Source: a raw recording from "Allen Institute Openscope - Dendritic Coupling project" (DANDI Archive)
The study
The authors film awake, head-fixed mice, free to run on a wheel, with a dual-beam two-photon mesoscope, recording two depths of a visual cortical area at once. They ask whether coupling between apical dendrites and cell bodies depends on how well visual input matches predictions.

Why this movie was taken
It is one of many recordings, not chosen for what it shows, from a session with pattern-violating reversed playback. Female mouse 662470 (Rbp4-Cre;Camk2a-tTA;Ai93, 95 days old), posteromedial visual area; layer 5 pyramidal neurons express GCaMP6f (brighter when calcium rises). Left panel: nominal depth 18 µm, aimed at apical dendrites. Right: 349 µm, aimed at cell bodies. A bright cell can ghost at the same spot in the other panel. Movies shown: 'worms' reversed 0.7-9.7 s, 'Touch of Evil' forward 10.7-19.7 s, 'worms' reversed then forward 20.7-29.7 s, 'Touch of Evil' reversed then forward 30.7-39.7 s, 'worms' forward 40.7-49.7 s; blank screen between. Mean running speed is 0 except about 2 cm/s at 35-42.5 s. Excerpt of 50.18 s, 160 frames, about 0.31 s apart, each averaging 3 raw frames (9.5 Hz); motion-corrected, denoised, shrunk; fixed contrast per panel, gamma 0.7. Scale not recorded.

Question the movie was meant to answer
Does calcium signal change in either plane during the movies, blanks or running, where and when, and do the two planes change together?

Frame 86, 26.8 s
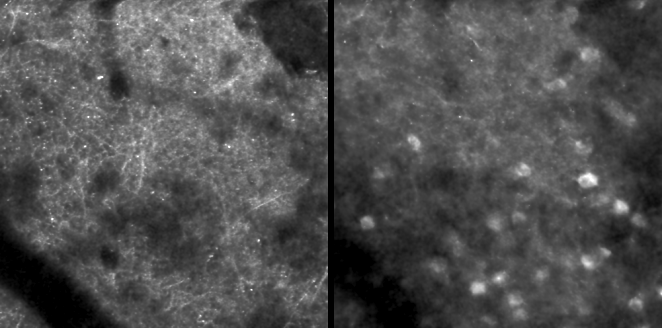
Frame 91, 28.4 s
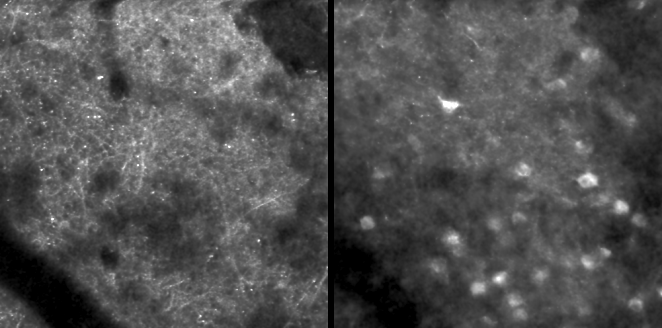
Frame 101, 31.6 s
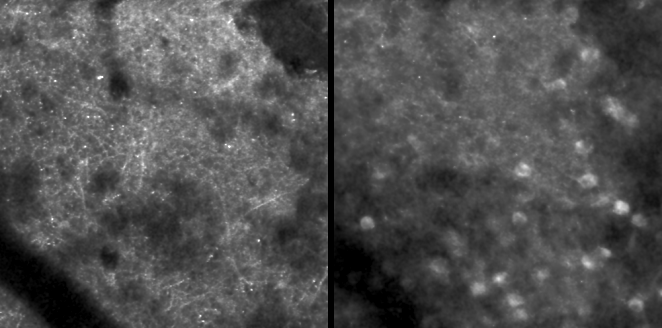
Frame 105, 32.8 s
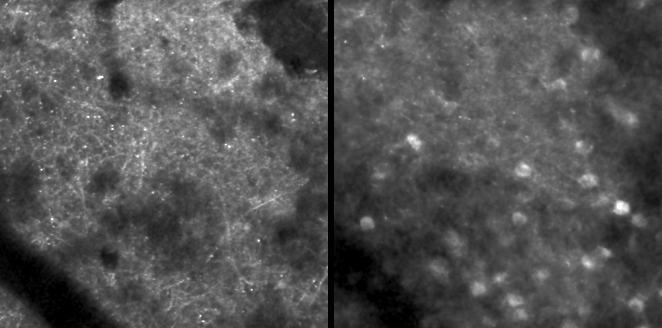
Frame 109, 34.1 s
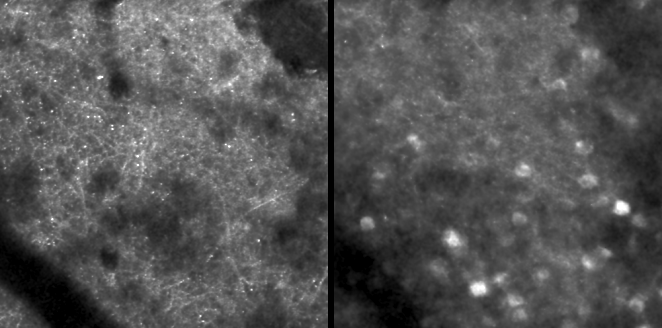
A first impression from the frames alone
The same tuft branch lights at nearly the same time into two 'worms' clips. Seen: the branch begins to rise at 26.8 s and fills at 27.1-27.5 s; it rises again at 46.4 s and fills at 46.7 s. The clips began at 20.7 and 40.7 s, so full-length filling comes about 6.4 and 6.0 s into each. The notes recorded the repeat but not this match. Inference: if the second half of the third clip shows the same forward frames at the same clip time, this is a candidate movie-feature-locked dendritic event. No such event was noted near the mirrored time in fully reversed 'worms' (about 3.7 s), which would fit direction dependence. Two events can match by chance, and the frame order of the split clip is not given.

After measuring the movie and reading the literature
Same dendrite flashes in two 'worms' clips
The same two fine nerve-cell branches flashed twice in 50 seconds, at roughly but not exactly the same point of two related film clips; two flashes in one movie are too few to say whether the film caused them.

The decisive test, aligning every 'worms' repeat of the session by displayed frame, cannot be run here: the excerpt has two events, and the record does not give the frame order of the split clip. Film locking is therefore undecided.

Layer 5 pyramidal cells send an apical tuft to the brain surface, where calcium events often fill many branches at once. The first reader saw one branch at the lower edge of the shallow plane light up in two 'worms' clips at similar clip times.

The flashes are real. Branch A and fainter process B brighten in frames 86-89 and 148-151, two of two events. Masks from each event coincide (241 of 249 pixels for A), and these are A's only strong events in 50 s, z about 10 and 18. Frames are steady, none repeats, saturation is slight, and the deep panel shows almost nothing there. That A and B belong to one tuft is inferred; B is weaker in the first event.

The match is loose. Onsets fall 6.26 and 5.81 s into the clips, centroids 6.63 and 6.08 s, and B agrees. Sampling alone should give gaps below 0.14 s, so the events are about half a second apart, though neuronal jitter could widen a true lock.

Chance is a serious rival but not a proven one. One region with two random events meets the strict rule in 0.3-0.6% of draws; with nine repeating shallow regions at least one match arises in 3-4.5%, and under looser same-movie rules in 39-56%. At 0.85 s tolerance the split and forward 'worms' clips share 4 of 5 regions, against 8 of 22 in other pairs (p = 0.14), which leans toward locking; at 0.5 s it is 1 of 5 against 3 of 22. Yet activity across 40 shallow and 37 deep regions does not repeat between the two second halves (r about 0).

Absence in reversed 'worms' says little for a branch that fires twice in 50 s, and a small local rise, 11% of the later event, does occur there at 4.4 s. Eleven days earlier, under Gabor patches, site A was quiet while neighbours fired; whether the same branch was in focus is unknown.

One caution: short events sit on a faint plateau of about ±3.2 s (16 shallow events), probably the denoiser, so weak 'build-ups' here should not be read as biology.

Correlated tuft events (PMC6974354) and movie-segment tuning in PM (PMC10619982) are known; no paper on this dataset was found. I judge the flashes confirmed and the match most likely coincidence (about 0.75).

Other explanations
1. Event locked to forward 'worms' frames (about 0.1). For: 2 of 2 events, strict p above. Against: 0.45-0.55 s gap, n = 2, unknown frame order of the split clip, no shared population pattern. Absence of a strong event in 1 of 1 reversed clip says little, and a small local rise occurs there.
2. Timing set by time since clip onset or expectation (about 0.07). Against: no strong event near 6 s in the other 3 of 5 clips.
3. Arousal, eye or body movement (about 0.06 as the cause of the match). Untested: no pupil data; mean running is 0 in both windows (metadata). Few other regions peak with either event (2 deep at 27.1-27.5 s, 1 other deep at 46.4-47 s), so no plane-wide surge.
4. Artefact (below 0.02 for the peaks). Motion, repeats, saturation and ghosting do not account for it. Motion correction, denoising, 3-frame averaging and shrinking could not move one branch alone twice, but the denoiser plausibly makes the ±3.2 s shoulders, and averaging limits timing to about 0.3 s per frame.
5. A and B are two neurons firing together (not excluded; 2 of 2 co-activations only). Event 2 also recruits a further faint set at about x 240-270, y 250-300, and B exceeds half of its own maximum only in event 2.

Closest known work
Nearest: PMC6974354 (opened, passages): layer 5 tuft signals in V1 are dominated by widespread, highly correlated transients (sibling-branch r = 0.92). Same: tuft branches light together. Differs: V1, sparse labelling, gratings or darkness. Left as new: only an untested, n = 2 clip-time match in PM.
PMC10619982 (opened, passages): 97% of AM-PM neurons tuned to segments of a repeated movie, about 6 movie-fields per cell. Same: PM and movie-time-specific firing. Differs: spikes, many repeats, continuous versus scrambled order, no dendrites.
PMC8397750 (opened, passages): V1 layer 2/3 cells respond to a repeated movie in sparse episodes stable in time with variable gain. Differs: cell bodies, V1, many trials.
PMC10860604 (opened, passages) and PMC10192216 (opened, passages): apical dendrites and somata with pattern violations; no natural movies in the passages returned.
PMC11677229 (abstract only, not opened): layer 5 tuft-wide calcium spikes acquire selectivity in barrel cortex.

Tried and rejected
Deep-plane ghost: too weak. Pre-event ramp: rejected, because the same ±3.2 s step surrounds unrelated short events. Shared population pattern in the second halves of the split and forward 'worms' clips: none (r = -0.01 shallow, 0.00 deep; no positive control). Over whole clips, some pairs of clips do show small shallow correlations above all lags (reversed-forward 'worms' r = 0.02, 'Touch of Evil' forward-'worms' forward r = 0.04), including between different films, so these are not read as film locking. Other regions matched between split and forward 'worms': at 0.85 s, shallow y81 x233 (2.3/2.9 s) and deep y259 x253 (3.3/4.1 s), both in the first half where direction should differ and with one event at 17% and 42% of peak. Matched rise in other recordings with 'worms': none consistent. Soma not identified: deep cells active at 27 s and at 46.7 s differ.

